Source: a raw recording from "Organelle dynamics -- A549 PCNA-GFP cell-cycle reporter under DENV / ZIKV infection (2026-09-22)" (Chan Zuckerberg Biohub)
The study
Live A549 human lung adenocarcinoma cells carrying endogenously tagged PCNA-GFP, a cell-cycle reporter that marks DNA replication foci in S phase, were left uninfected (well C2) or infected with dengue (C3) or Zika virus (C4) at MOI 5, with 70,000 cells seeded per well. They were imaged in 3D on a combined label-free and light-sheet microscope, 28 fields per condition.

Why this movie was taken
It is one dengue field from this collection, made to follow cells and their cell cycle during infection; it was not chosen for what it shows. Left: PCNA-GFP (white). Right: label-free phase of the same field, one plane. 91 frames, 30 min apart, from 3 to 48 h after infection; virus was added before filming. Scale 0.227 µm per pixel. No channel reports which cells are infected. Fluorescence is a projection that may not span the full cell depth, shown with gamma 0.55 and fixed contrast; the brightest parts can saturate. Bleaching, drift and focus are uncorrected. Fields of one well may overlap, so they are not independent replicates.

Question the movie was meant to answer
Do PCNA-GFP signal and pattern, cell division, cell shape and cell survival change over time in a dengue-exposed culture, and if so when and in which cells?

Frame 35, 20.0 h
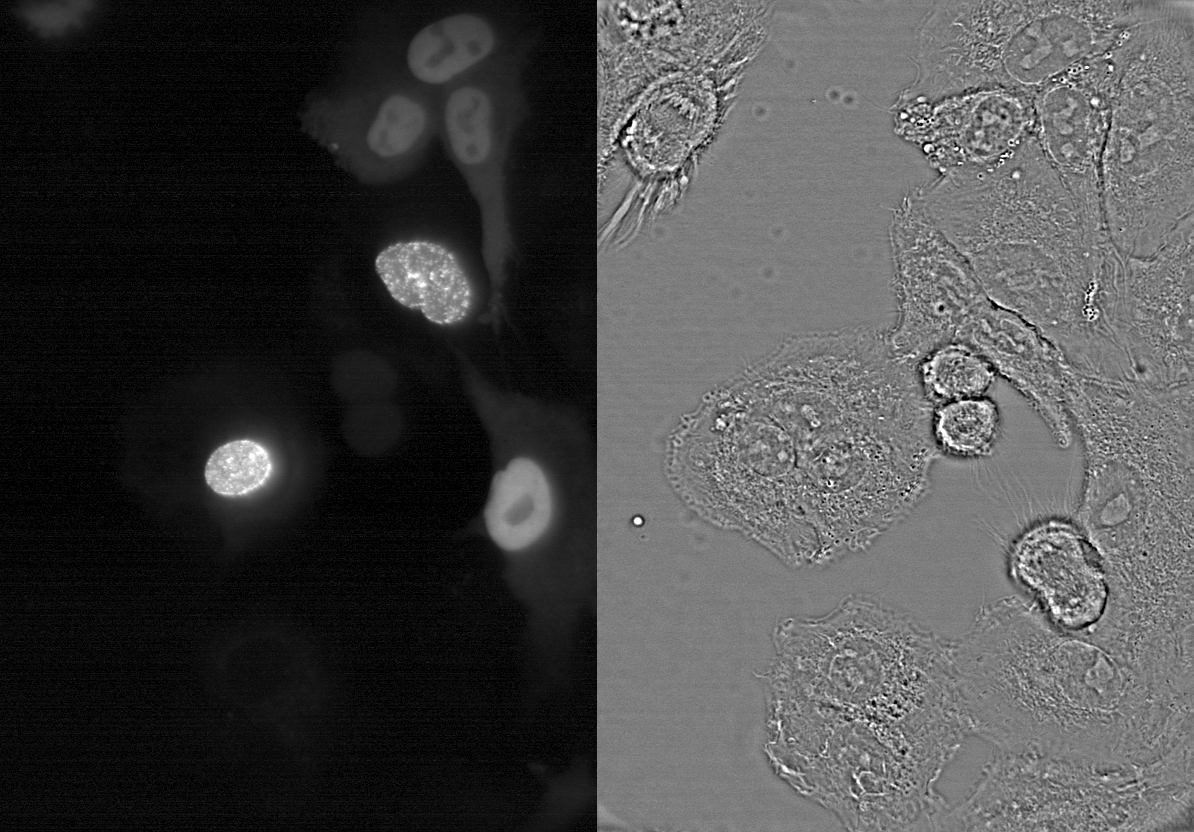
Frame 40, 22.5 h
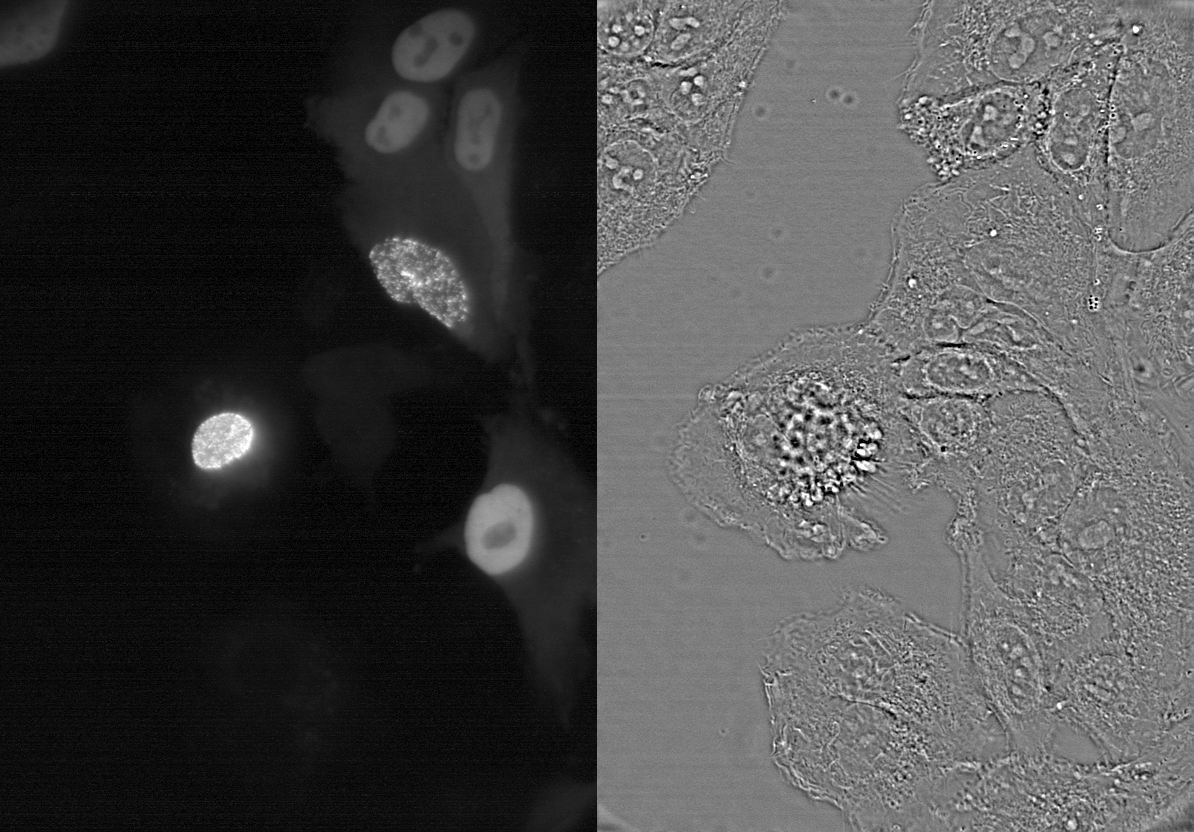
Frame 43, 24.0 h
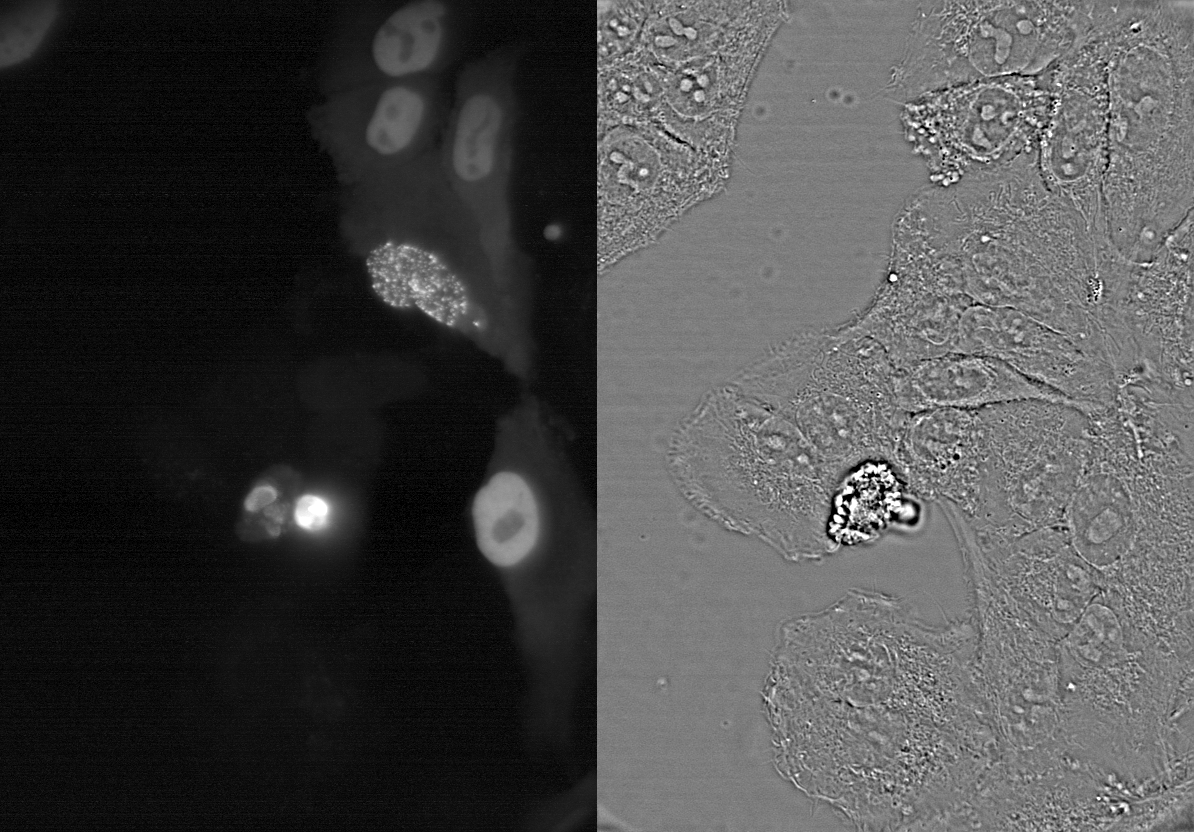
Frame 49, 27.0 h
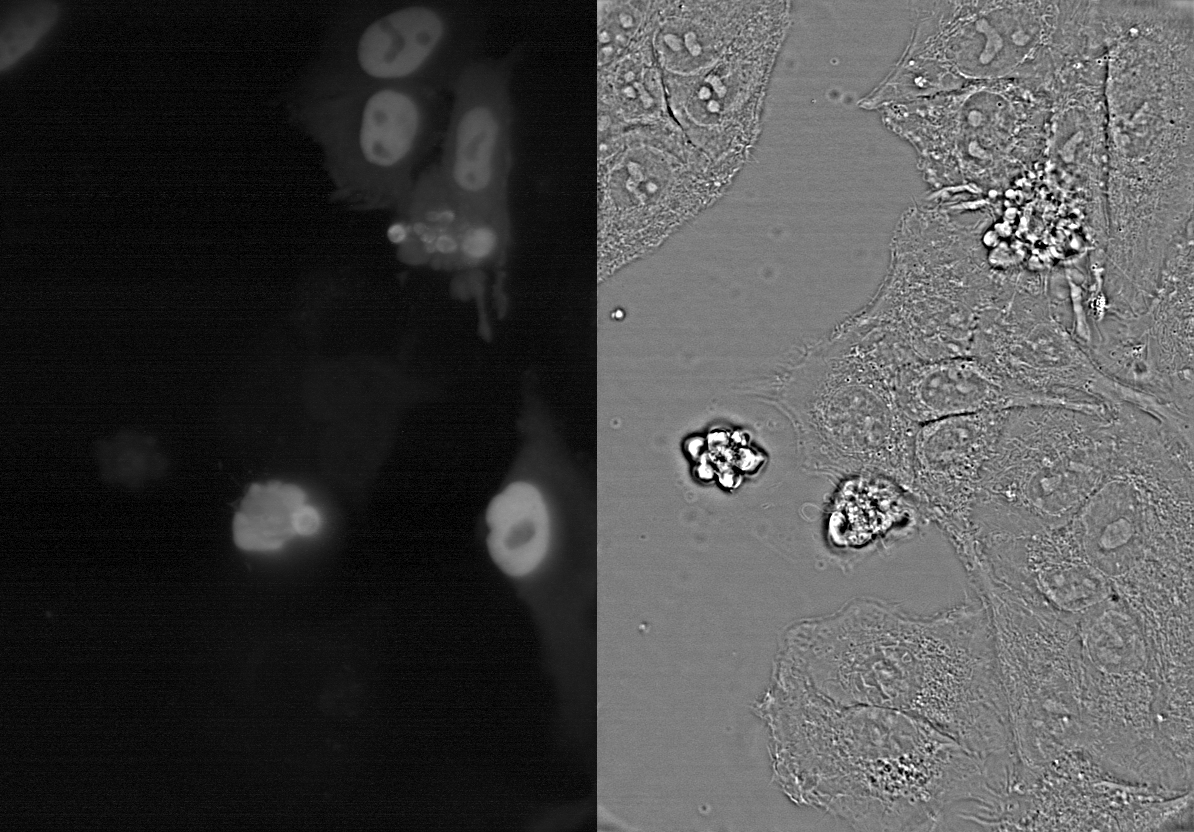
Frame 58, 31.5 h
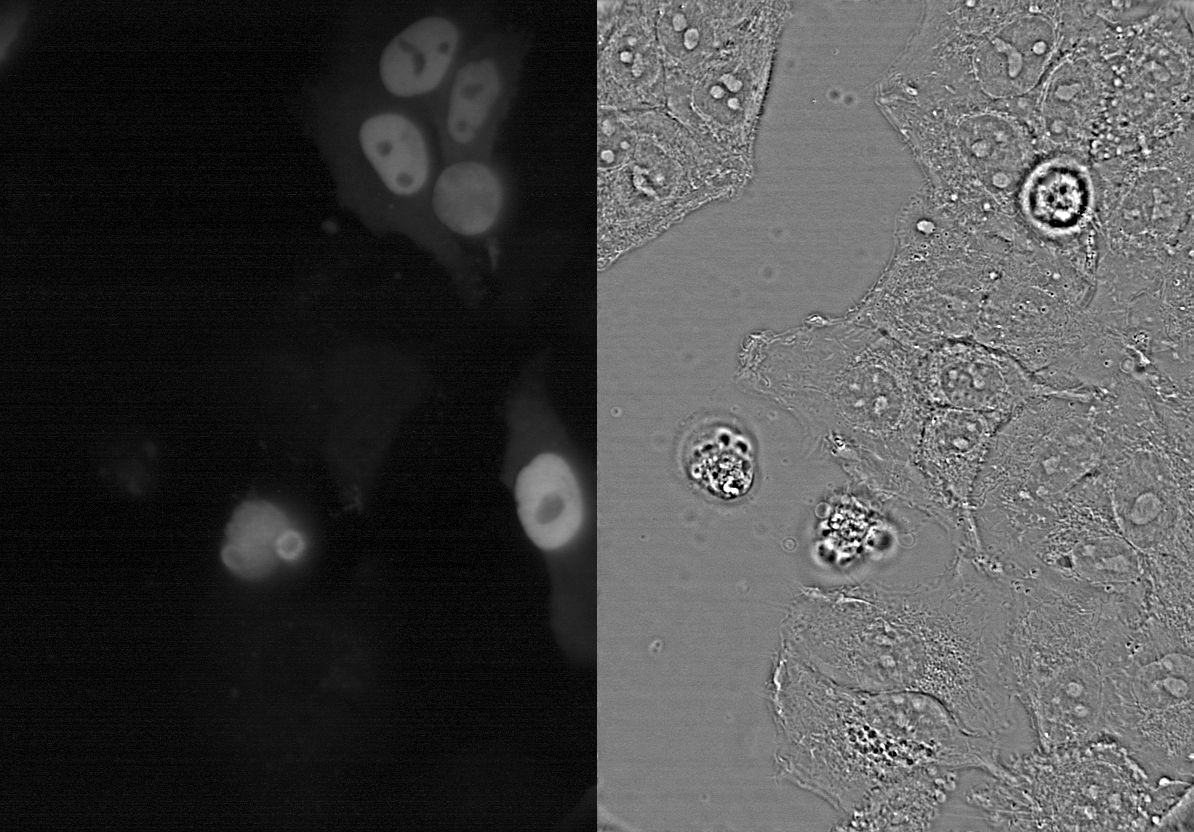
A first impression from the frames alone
Sharp PCNA foci appear at rupture and strengthen for four hours while soluble PCNA stays in the cytoplasm. Seen: at 22.5 h the nucleoplasm darkens, the cytoplasm brightens and many discrete foci appear. By 24-26 h these look brighter, coarser and better separated, although cytoplasmic PCNA shows no obvious return to the nucleus. Removing the soluble pool would unmask existing foci, like a natural detergent extraction, but it does not easily explain foci that grow brighter afterwards. Clamps may still be loading in a leaky nucleus, perhaps for repair of chromatin exposed to cytoplasmic nucleases. In other cell types many interphase ruptures reseal and re-import within minutes to a few hours, so this looks like failed repair.

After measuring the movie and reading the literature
Replication-clamp spots return as one nucleus leaks
In one cell of a dengue-exposed culture, a nucleus whose replication spots had mostly faded grew a small bulge and leaked, and by the next frame, half an hour later, dozens of spots of the DNA clamp PCNA stood out again and stayed about equally bright for three hours, shortly before the cell died.

This is one event in one cell. The tests that would settle its cause (envelope, DNA-damage and EdU markers, FRAP, the z-stack) could not be run, and the claim that foci strengthen over four hours came out against: focus peaks, top-hat and focal excess show no sustained rise from 22.5 to 25.5 h and rise only in the last two frames before death.

The cell enters S phase at about 7 h and has coarse late-S foci at 19.5 h. These fade by 21.5 h, texture SD falling from 125 to 47, to smooth nuclear PCNA with a few clusters near the nucleolus. The nucleus was leaving S phase rather than in the middle of it.

At 22.0 h a smooth bleb full of PCNA protrudes from one tip. At 22.5 h the nucleus has lost about a quarter of its signal, and the cytoplasm has risen from 8 to 37 and stays high until death. The total over the cluster is conserved (4.33 to 4.27) and neighbours are stable. Loss of the nuclear barrier, probably rupture at the bleb, is well supported; the envelope itself was not imaged. The cell blebs and breaks up at 27 h.

In that same interval foci stand out: strong peaks go from 18 to 42. Is this only unmasking, like a detergent extraction? Evidence is divided. For something more, absolute focus peaks hold (448 to 461) while the gaps between them lose 112 units, and tile regression gives slope 1.27. Against it, total focal excess rises only 5%, the slope from 21 h before the bleb (36 to 40... frames 20.5 to 22.5 h) is 1.01, residuals of this size are usual in S-phase pairs, and a slight rise began before the leak. Soluble PCNA excluded from dense chromatin, or a projection of partial depth, could produce the remainder. I put more than unmasking at about 55%, and repair-driven loading at about 15%. Late coarsening may be pre-apoptotic.

A scan that recovers this event found no equivalent in 5 other movies (3,703 nucleus links), but it cannot detect ruptures without foci, so how often rupture produces foci is unknown. Infection status is unknown, so nothing can be said about dengue.

Rupture with prolonged leak, DNA damage and death is known (PMC7529418; a check, PMC13618999), as is dengue protease damage to nucleoporins. What I did not find in limited searches is PCNA foci becoming prominent again at rupture. Laser rupture of late-S/G2 nuclei with fast imaging, FRAP, EdU and gammaH2AX would decide.

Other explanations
1. Unmasking alone, with uneven soluble PCNA (about 40%). For: foci partly keep their positions (tile r 0.70 from 39 to 40), focal excess is nearly unchanged, slope 36 to 40 is 1.01, foci are then flat for 3 h. Against: slope 39 to 40 is 1.27; peaks do not fall with the soluble loss.
2. Pre-apoptotic permeabilisation with nicking or compaction. For: death 4.5 h later, coarsening and rise at 26-26.5 h. Against: local bleb first, cell flat, about 3 h of steady foci. Caspase was not tested; it may explain the final hour.
3. Resumed or unfinished S phase beginning before the leak. For: slight texture rise in frame 39. Against: resemblance to the 19.5 h pattern is only r 0.50. Not excluded without EdU.
4. Aberrant mitotic entry. Against: no rounding, nuclear outline and foci persist.
5. Projection, focus, bleaching or an overlapping cell. The leak itself is not explained this way (conserved total, stable neighbours). Foci contrast could be partly created by an intensity-weighted or partial-depth projection, or by a z shift on deflation; the z-stack was not available.

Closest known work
Nearest opened: PMC7529418 (passages read), review. Same: spontaneous nuclear rupture, prolonged leak, DNA damage and death (mean rupture 2.9 h and one-third dying in lamin-B1-null neurons; never repaired in B2-null). Differs: NLS-GFP reporters, lamin-deficient cells; no passage returned for PCNA.
PMC13618999 (passages read), review: TREX1 entry, leakage of repair factors, resealing in minutes to hours; no PCNA-focus passage returned.
PMC10329659 (passages read): cell cycle and envelope repair in glioblastoma; no PCNA passage returned.
PMC7354628 (passages read): DENV/ZIKV protease alters nucleoporins; a lead for viral leakiness, no live rupture or PCNA.
Not opened, search results only: PMC13761373 and PMC12669966 (blebs and ruptures, NLS-GFP); PMC6546911 and PMC4956615 (PCNA unloading and retention).
Left as new: live PCNA foci becoming prominent again at a nuclear leak near the end of S phase, in one cell.

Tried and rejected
The first scan gave no output. The second missed the known event; its negative result was discarded and its 16 hits in other movies, which required a haze drop and ring rise but no texture rise, were not systematically viewed (one was), so ruptures without foci are not excluded. The third scan finds the known event. Steady growth of foci was tested and not found. Global rigid registration was replaced by tiles because the nucleus deforms. An estimate that about 1.35 of 2.06 million units remained bound assumes soluble PCNA equilibrated and is not used as evidence. The search for PCNA refocusing in G2 could not be run, so the literature negative is incomplete. My earlier draft said 'hundreds' of spots and that all 6 scan hits were viewed; the measured counts are 64 peaks above 100 (42 above 200), and 5 of 6 hits.

